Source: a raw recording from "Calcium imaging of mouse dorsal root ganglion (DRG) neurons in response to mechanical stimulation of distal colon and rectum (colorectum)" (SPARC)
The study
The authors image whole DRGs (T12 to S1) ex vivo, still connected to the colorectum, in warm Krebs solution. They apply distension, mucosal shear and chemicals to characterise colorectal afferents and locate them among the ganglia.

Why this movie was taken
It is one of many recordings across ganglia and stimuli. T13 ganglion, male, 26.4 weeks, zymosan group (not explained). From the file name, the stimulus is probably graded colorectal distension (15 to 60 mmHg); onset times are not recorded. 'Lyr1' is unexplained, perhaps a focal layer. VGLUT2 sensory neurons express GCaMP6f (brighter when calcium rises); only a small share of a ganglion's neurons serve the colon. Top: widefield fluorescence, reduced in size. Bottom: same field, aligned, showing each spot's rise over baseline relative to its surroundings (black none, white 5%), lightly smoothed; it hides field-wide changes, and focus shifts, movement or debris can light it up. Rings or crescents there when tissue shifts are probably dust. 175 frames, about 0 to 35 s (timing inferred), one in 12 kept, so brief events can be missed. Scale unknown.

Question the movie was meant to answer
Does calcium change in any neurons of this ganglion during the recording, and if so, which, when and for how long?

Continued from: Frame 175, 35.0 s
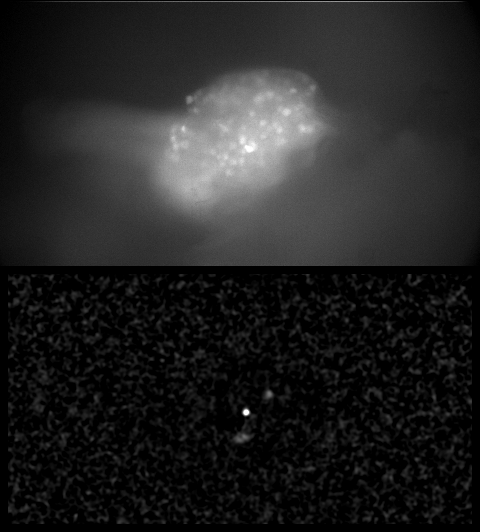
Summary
Stretch or chemicals acting on gut endings can make sensory axons spike. Spikes that invade the soma open calcium channels, and GCaMP6f brightens until pumps and exchangers clear the calcium. In this T13 ganglion most neurons stayed silent while a few, mostly central, probably fired at different times and repeatedly.

A trunk-side neuron was active from about 1.4 to 9 s and again, at exactly the same place, from 12.3 to 17 s. A second neuron, toward the tapering end, fired in short bouts near 2.5, 5, 8 and 14 s, then at 16 to 19 s and from 31 s to the end. A central neuron began at about 11.5 s, paused near 16 s, then fired in bouts until about 23 s. At about 20.9 s two cells that had responded weakly before rose together. The one near the trunk-side margin faded by about 27.8 s, while the small soma beside the brightest cell climbed for about 3 s to some 13% above rest and stayed there. A nearby two-lobed patch, probably two neurons, was raised from about 22 s. Between 23.5 and 26.4 s diffuse glow fell across the whole field, by about 10% around the ganglion and 3% within it, while the somata stayed sharp; this disturbed weaker signals in the map but was not a clear focus shift.

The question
Partly answered: calcium very probably rises in a few neurons. The strongest case is the small soma beside the brightest cell, from about 20.9 s to at least 35.0 s; it is compact, far larger than movement could produce, and saturates the map at 23.1, 25.9 and 35.0 s, before, during and after the loss of glow. The central neuron (about 11.5 to 15.5 s, 12.1 s frame, and 17.3 to 23 s), the trunk-side neuron (1.4 to 9 and 12.3 to 17 s), the second neuron (bouts from 2.4 s) and the margin cell (weakly at 10.5 to 13.3 s, strongly at 20.9 to 27.8 s) are also convincing, because their signals are compact and do not follow the ganglion's small movements. The two-lobed patch and the blurred cell of 6 to 12 s are probable. The soft patch at the tapering end is less certain, since its second appearance, at 13.3 to 18 s, coincides with a small displacement.

Nothing here ties the activity to distension. Onsets are scattered and pressure timing is missing. In a mucosal-shear recording of the same ganglion and focal layer, the central neuron, the small soma and both lobes are active too, so these cells may simply fire on their own. Field-wide or brief events could be missed.

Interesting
1. The small soma holds raised calcium for 14 s, while the central and second neurons fire in bouts. In an earlier study with a similar preparation each distension step lasted 5 s (PMC6513768); if that holds here, the plateau outlasts any single step. Permanent damage is unlikely, because the same soma falls back to its resting level within about 15 s in the shear recording. I am confident of the difference in time course but not of its cause. Repeated timed distensions, with recording from the axon, would test it.

2. Much of this may be ongoing activity. Several cells fire under both stimuli, yet afferents answering both stretch and mucosal contact are described in the pelvic pathway, not the splanchnic one that serves thoracolumbar ganglia (PMC6288476). In other work, inflammation raises spontaneous calcium transients in DRG neurons, and a nerve block silences them (PMC11017743). My confidence is moderate. A recording without stimulus, then lidocaine on the nerve, would test it.

3. Active cells lie close together in the central cluster, and two separated cells start together at 20.9 s. In other work colonic inflammation increases gap-junction coupling between satellite glia and makes neurons hyperexcitable (PMC4602093), so neighbours could influence each other, or a gut event could drive the joint start. My confidence is low, because time courses diverge, focus favours this region and coincidence is possible. Gap-junction blockers, uninflamed ganglia and simultaneous pressure recording would test it.

